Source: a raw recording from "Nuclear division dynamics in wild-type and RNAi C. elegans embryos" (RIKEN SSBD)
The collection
3D time-lapse DIC recordings of early C. elegans embryos, either wild type (N2) or with one gene silenced by RNAi, made to measure nuclear division dynamics.

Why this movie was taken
It is one of many recordings in that collection, here an embryo after RNAi of glp-1 (F02A9.6). Nobody chose it for what it shows, so it may be uneventful. Imaging is label-free DIC: there is no fluorescent marker, and grey levels show optical relief, not the amount of any molecule. The six panels are six focal planes of the same embryo, 3.5 µm apart, in reading order, so a nucleus can pass from one panel to the next; they are not six embryos. Scale 0.158 µm per pixel. There are 179 frames, 40 s apart, from 0 to 118.7 min of recording; time since fertilisation is not recorded. Anterior is not marked. Each frame was shrunk and divided by its median brightness, so overall brightness cannot be compared between frames. 31 frames are missing from this copy and appear black; these are gaps, not events. No control is shown alongside.

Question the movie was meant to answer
When and where do the nuclei of this embryo divide, and how do they move, over the recorded period?

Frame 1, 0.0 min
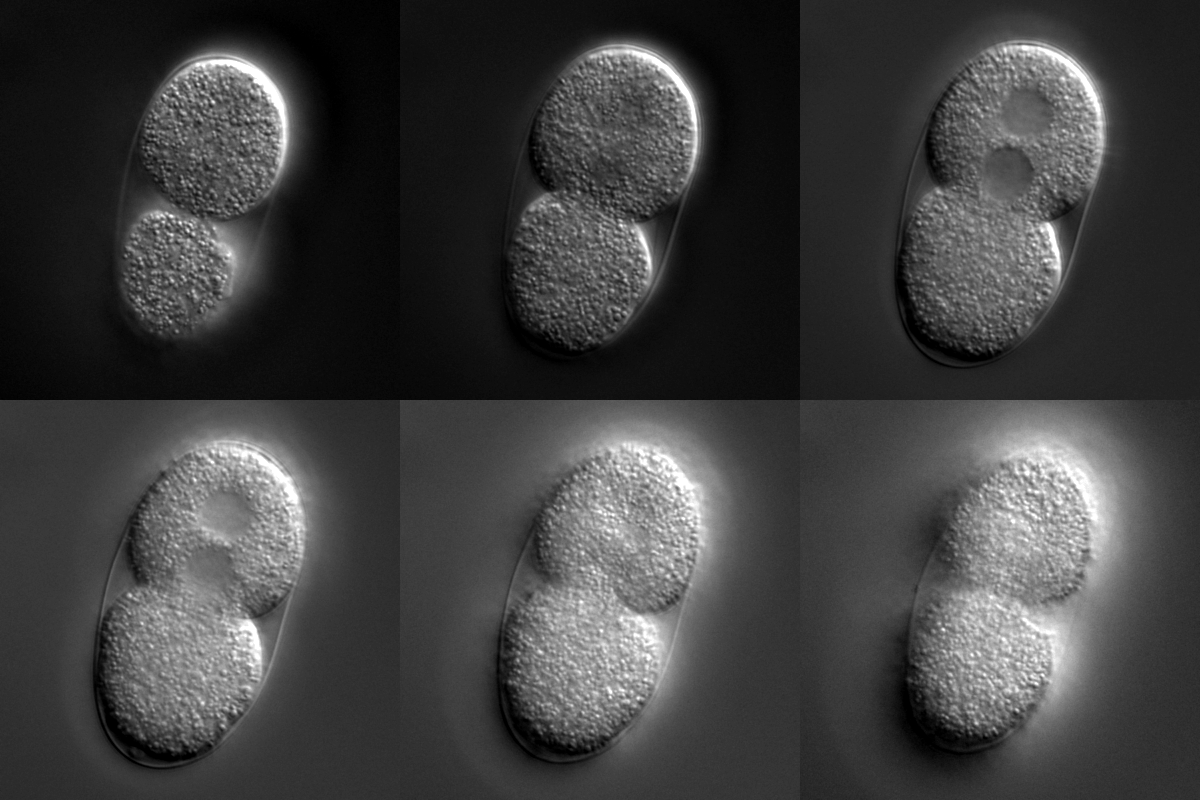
The embryo is a zygote preparing for its first division. It is a single cell in an eggshell, with dense yolk granules and clearer round nuclei that exclude them, which is what DIC reveals here. Normally, sperm-derived centrosomes and PAR proteins polarise the cortex, actomyosin contracts toward the anterior, and microtubules with dynein bring the maternal and paternal pronuclei together. Unequal, asynchronous divisions then produce AB, P1 and their descendants.

RNAi targets glp-1, a Notch-family receptor. In other work, GLP-1 acts from about the four-cell stage, when P2 signals to ABp, and later in inductions of other AB descendants. The first divisions should therefore look nearly normal; any effect would more likely appear later, in cell fates or lineage timing. Knockdown is not verified here.

The zygote is now at pseudocleavage: a deep furrow pinches its middle, yet the cytoplasm remains continuous in the central planes. Both pronuclei lie in one lobe and none is visible in the other, arguing against two daughter cells. Because pronuclei normally meet posteriorly, that lobe is probably posterior. The pronucleus beside the furrow is probably maternal, having crossed the constriction toward the paternal one. They are close but still separate.

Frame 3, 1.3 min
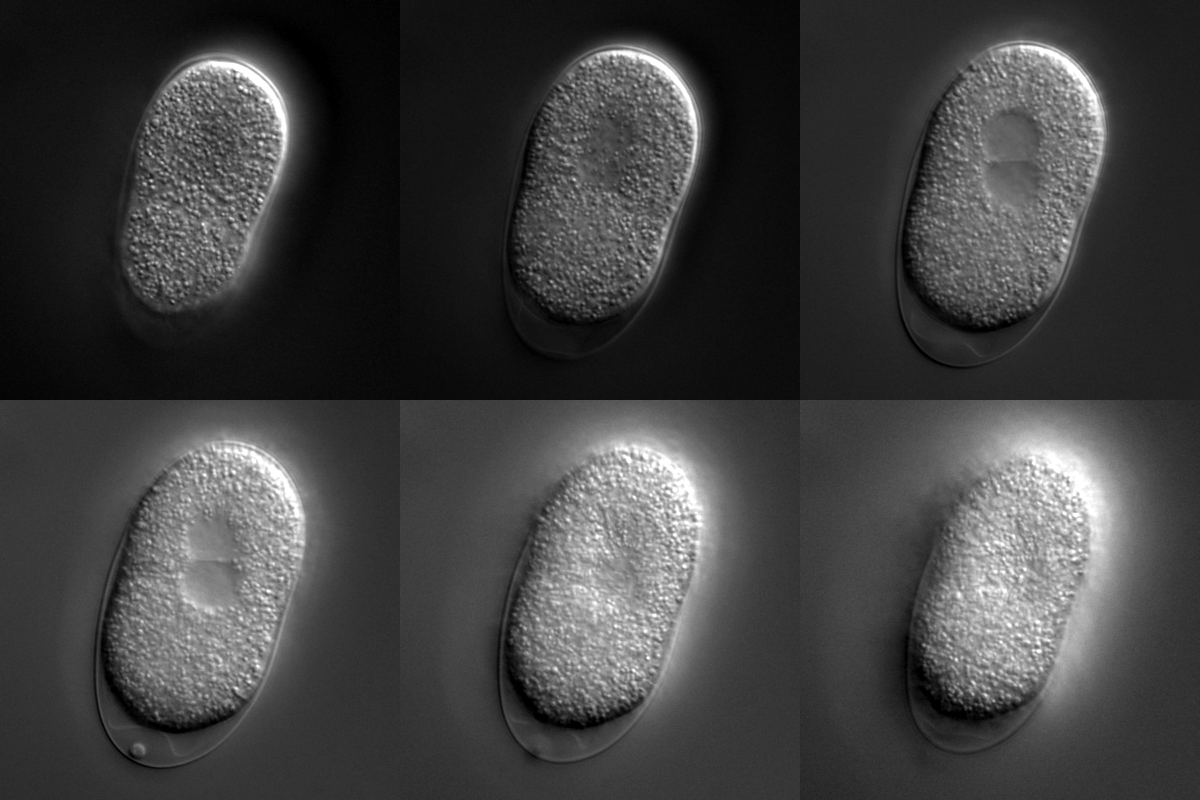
The zygote has left pseudocleavage and its pronuclei have met. The furrow has relaxed completely, leaving one smooth oval cell, which confirms that it was not cytokinesis. Actomyosin tension around the waist has probably fallen; as cytoplasm refilled the waist at constant volume, the cell shortened, withdrawing from one end of the eggshell while its other end stayed against the shell.

The pronuclei now press together along a flat interface, with both envelopes still apparently intact. The presumed paternal pronucleus, farther from the old furrow, moved more toward the cell centre, and the pair sits slightly off centre. This fits dynein and astral microtubules completing capture and starting to centre the pair. The interface lies across the long axis; normally centrosomes flank it, so the complex must rotate about 90° before division.

A small round body in the vacated space is probably a polar body, supporting that end as anterior. Nothing here suggests a glp-1 effect.

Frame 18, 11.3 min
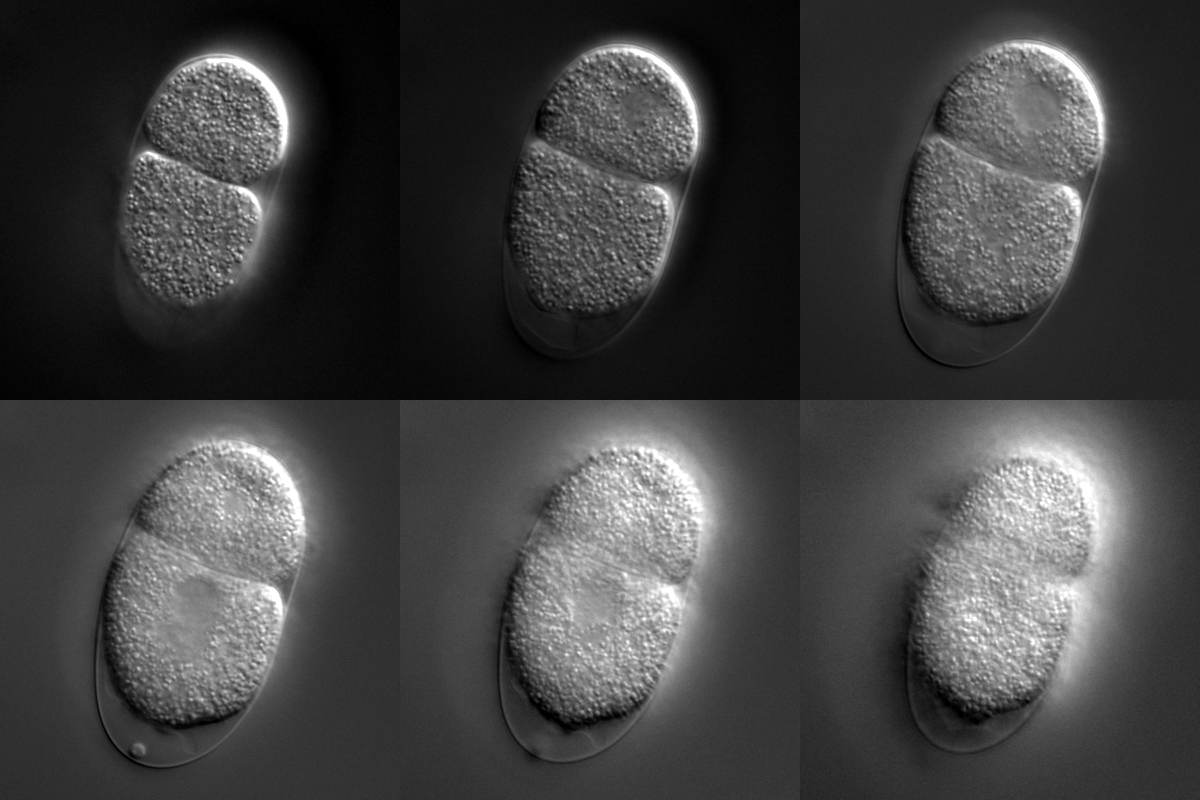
The zygote has completed its first mitosis and divided unequally into AB and P1. The paired pronuclei first reached the cell centre, with their interface turning and tilting through depth; dynein pulling on astral microtubules is the probable cause. By 4.7 min their sharp outlines had gone, consistent with envelope breakdown and spindle assembly. At 6.7 min clear, granule-free zones stretched along the long axis as shallow furrows formed, suggesting anaphase.

By 8.0 min the furrow had cut across the outermost planes but only notched the central ones, as expected of an actomyosin ring closing inward. Now a continuous boundary separates the daughters, and each has a clear area where its nucleus is probably re-forming, at different depths.

The larger daughter, beside the presumed polar body, is probably AB, and the smaller P1, supporting the earlier axis assignment. In wild type, PAR polarity strengthens posterior spindle pulling and shifts the cleavage plane. That machinery appears to work here, as expected before GLP-1 signalling matters.

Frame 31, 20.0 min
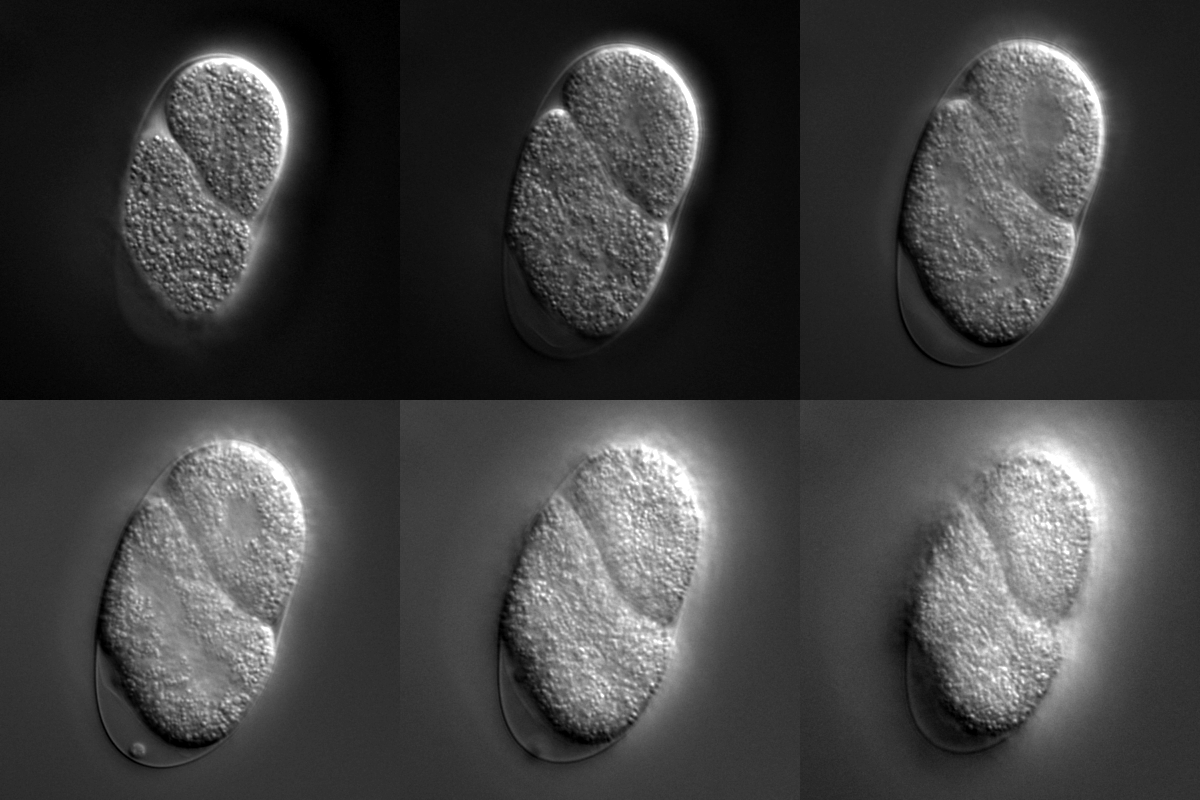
AB has entered its second-cycle mitosis and reached anaphase ahead of P1. Both nuclei first re-formed as clear, round spaces and moved toward their cell centres. By 17.3 min AB's nucleus had lost its crisp circular outline while P1's stayed sharp, and by 18.7 min AB held only a diffuse clear zone, consistent with envelope breakdown and spindle assembly. AB leading supports its identity; in wild type, its greater size, more PLK-1 and weaker checkpoint delay bring it into mitosis first.

AB also bulged into P1, probably through mitotic rounding. Between 18.7 and 20.0 min it elongated obliquely, with separated clear zones probably marking the spindle poles or segregating chromosomes. No complete furrow divides it yet. The spindle is probably skewing within the tight eggshell: one end of AB slides alongside P1, tilting their boundary. That end would normally become ABp, marking the future dorsal side.

P1's nuclear space is now elongated and less distinct, suggesting approaching mitosis. All this precedes ABp's need for GLP-1.

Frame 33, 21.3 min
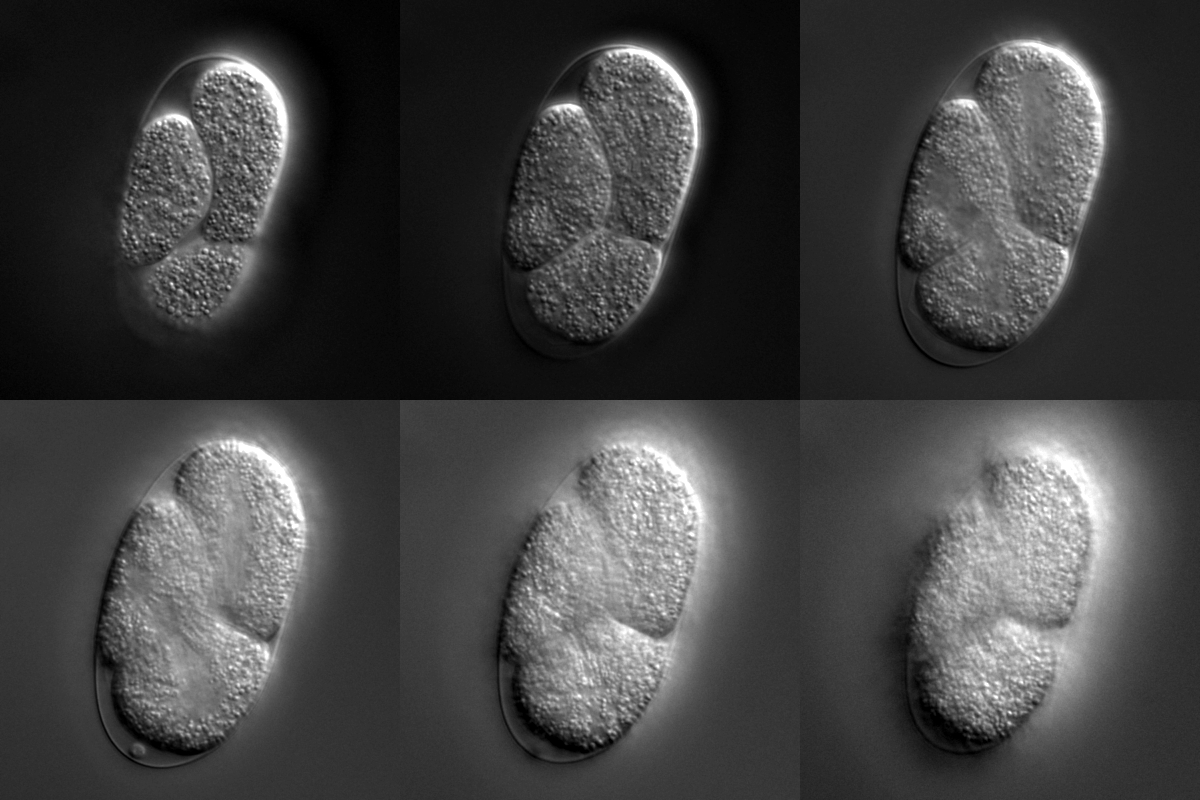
AB is now in cytokinesis, while P1 has assembled its spindle and is probably entering anaphase. In the first two planes a finished boundary separates AB's daughters, but in the central and deeper planes cytoplasm still joins them, with a streaked, granule-poor bridge that is probably the spindle midzone. The actomyosin ring therefore seems to be closing off-centre, faster on one face of the embryo, a common asymmetry in early C. elegans divisions.

The daughter beside the polar body is presumably ABa. Its sister, sliding alongside P1, is presumably ABp, supporting the dorsal assignment.

P1's oval nuclear area has become a narrow clear streak along its lengthened body, consistent with a spindle aligned toward AB, unlike AB's oblique one. No furrow crosses P1 yet. Its anterior end, normally the future EMS, now abuts ABa, while its other end should form P2.

The rhomboid four-cell layout is emerging normally. P2-to-ABp signalling through GLP-1 would follow P1's division.

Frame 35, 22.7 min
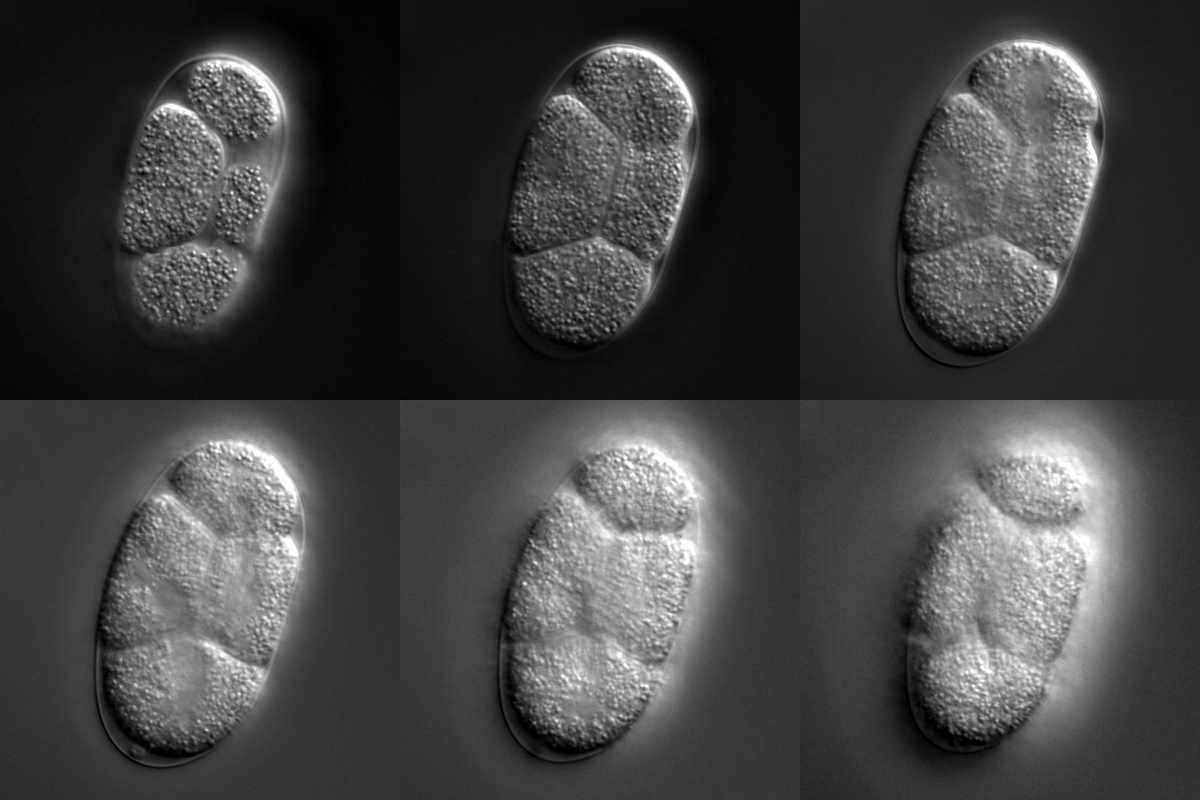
AB's daughters have now almost separated, and P1 has entered cytokinesis about two minutes behind, a lag typical of wild type. The AB bridge narrowed first: at 22.0 min it persisted mainly in the central and deeper planes, and now a boundary separates ABa from ABp through most planes. ABa holds a diffuse granule-poor area, probably around its centrosome and re-forming nucleus.

P1 stayed elongated without a clear furrow at 22.0 min, then within 40 s its furrow cut through the outermost planes on both faces. Cytoplasm still joins its halves in the middle planes, where notches indent the sides, as expected of an actomyosin ring closing toward the spindle midzone.

The cleavage plane lies toward the posterior, leaving a smaller presumptive P2 and a larger EMS, which suggests that P1's own PAR-based asymmetry works. P2 already touches ABp, the contact through which its ligand APX-1 normally activates GLP-1. The arrangement for signalling is therefore in place, but DIC cannot show whether ABp receives the signal.

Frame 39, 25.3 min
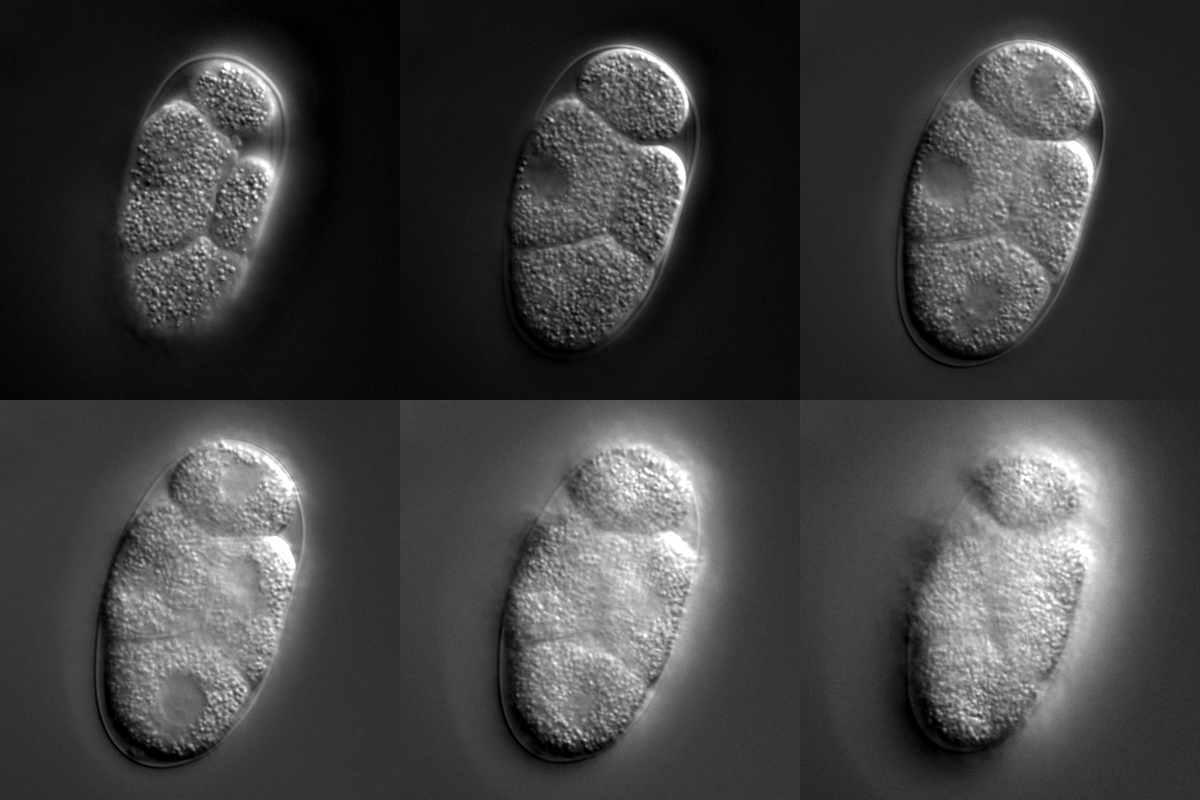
The embryo has completed its four-cell stage and is returning to interphase. Between 22.7 and 24.0 min the cytoplasmic link within P1 was lost, and a boundary now separates P2 from EMS in the planes where it can be resolved, so P1's actomyosin ring has probably closed.

Nuclei re-form in the same order as the divisions. ABa's becomes a clear circle first, seen from 24.0 min, and ABp's is distinct by 24.7 min, near its outer, presumed dorsal surface. EMS and P2 still hold more diffuse clear areas, EMS's close to its outer side, as expected if they left mitosis about two minutes later. Envelope reassembly and nuclear import probably swell each nucleus and push yolk granules aside.

The cells also flatten against one another, probably as mitotic cortical tension falls and adhesion spreads their contacts. P2 touches ABp but not ABa, so normal APX-1 signalling would be restricted to ABp. This geometry looks wild type; a GLP-1 defect in ABp's fate would be invisible here.

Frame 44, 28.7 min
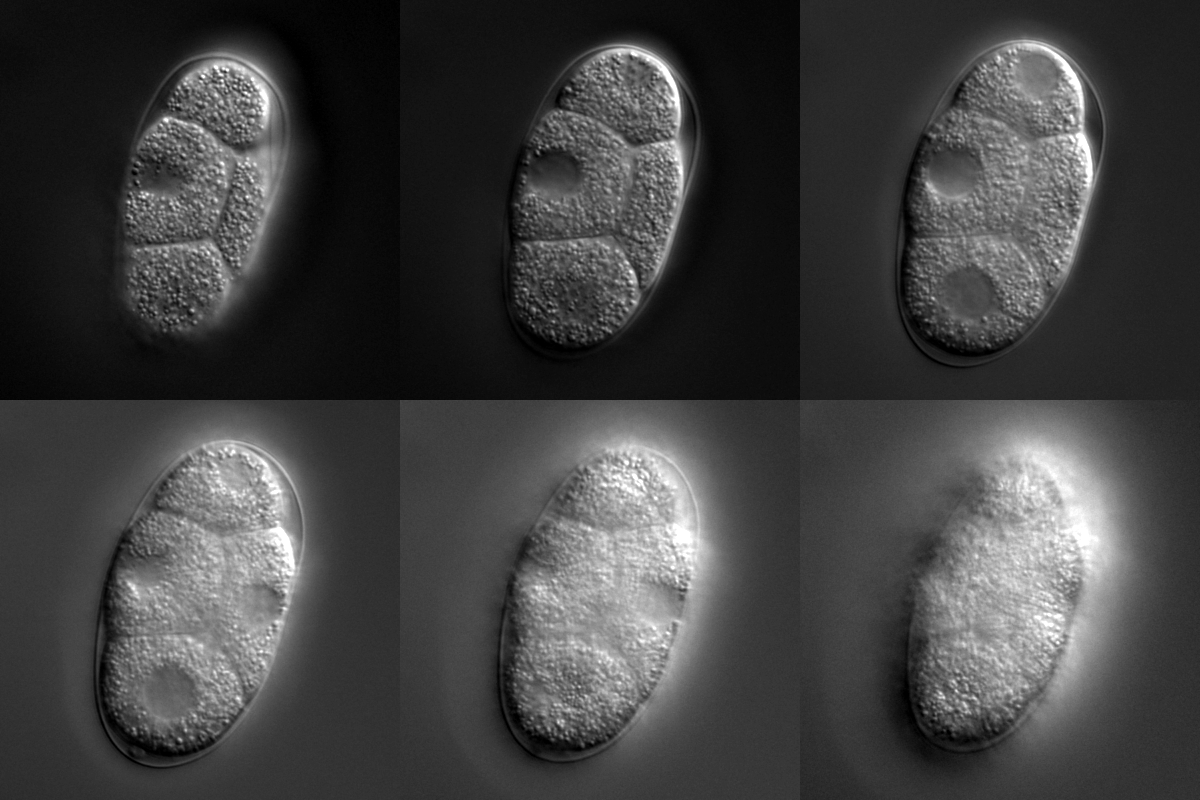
All four cells are now in interphase with well-formed nuclei, and they are packing more tightly. The nuclei of ABa and ABp, the first to leave mitosis, have swollen into broad, sharply outlined discs, probably as nuclear import and DNA replication proceed. EMS and P2 catch up: a distinct EMS nucleus appears in the deeper planes by 26.7 min and stays near its outer, presumed ventral surface, while P2's becomes a clear circle at its posterior end, on the EMS side. None has lost its outline, so no third-round mitosis has begun.

Shape changes more gradually, then most visibly from 27.3 to 28.7 min. P2 loses its rounded form and spreads over ABp's shoulder, and the notch between P2 and EMS narrows, probably through falling cortical tension and cadherin adhesion. The persisting, apparently widening P2–ABp contact leaves room for APX-1 to reach any remaining GLP-1. Receptor loss would not be expected to prevent this packing.

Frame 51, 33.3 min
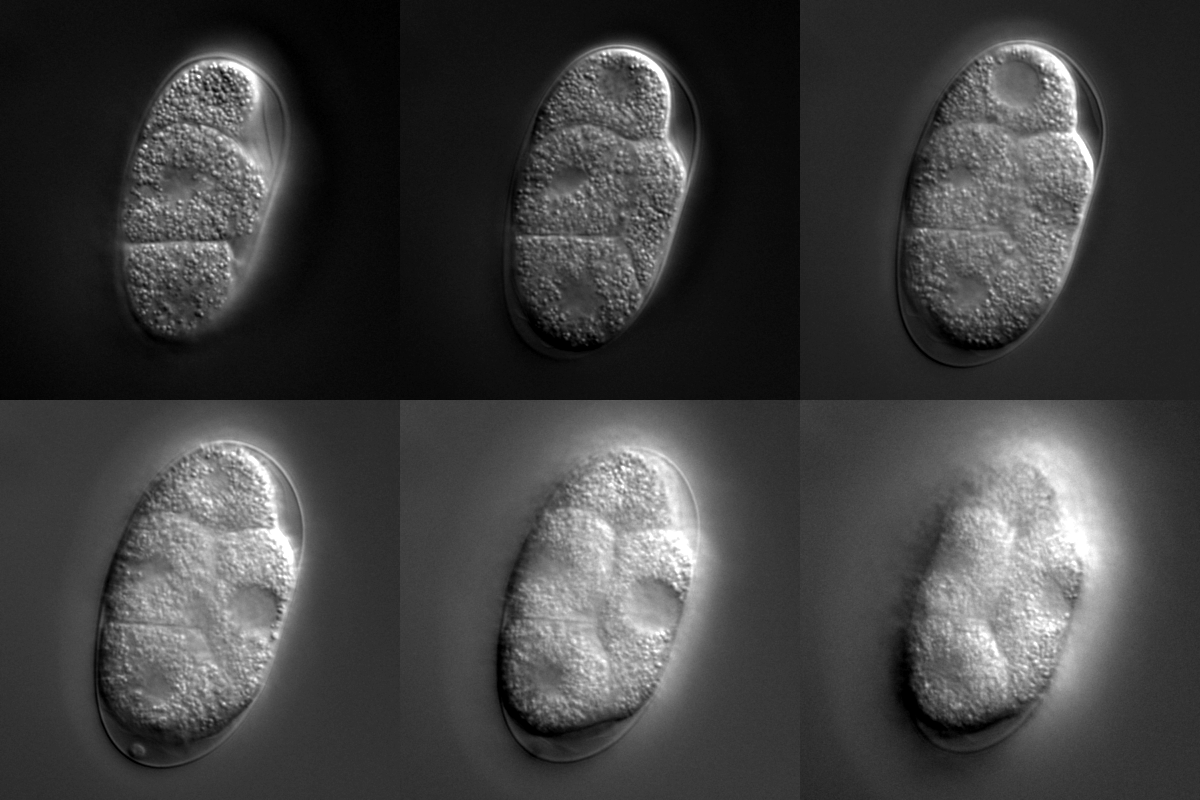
ABa and ABp have entered their third-round mitosis together, while EMS and P2 remain in interphase. The AB sisters' nuclei kept sharp outlines until 30.0 min; by 32.0 min both were diffuse, consistent with nuclear envelope breakdown in the intervening gap. The smaller clear zones that replace them, at several depths in each cell, are probably spindle poles or spindle regions.

The pair then changed shape fastest at 32.7–33.3 min. ABa pulled away from the anterior eggshell, and both cells bulged into the deepest plane as separate lobes, while ABp also spread over EMS in the first plane. Mitotic rounding followed by elongation through depth would explain this. Their spindles are therefore probably near anaphase along the viewing axis, normally left–right in a lateral view; no furrow is resolved.

EMS and P2 nuclei are larger and crisp, with EMS's displaced slightly inward. The AB sisters' synchrony is normal and does not show whether ABp received GLP-1 signalling.

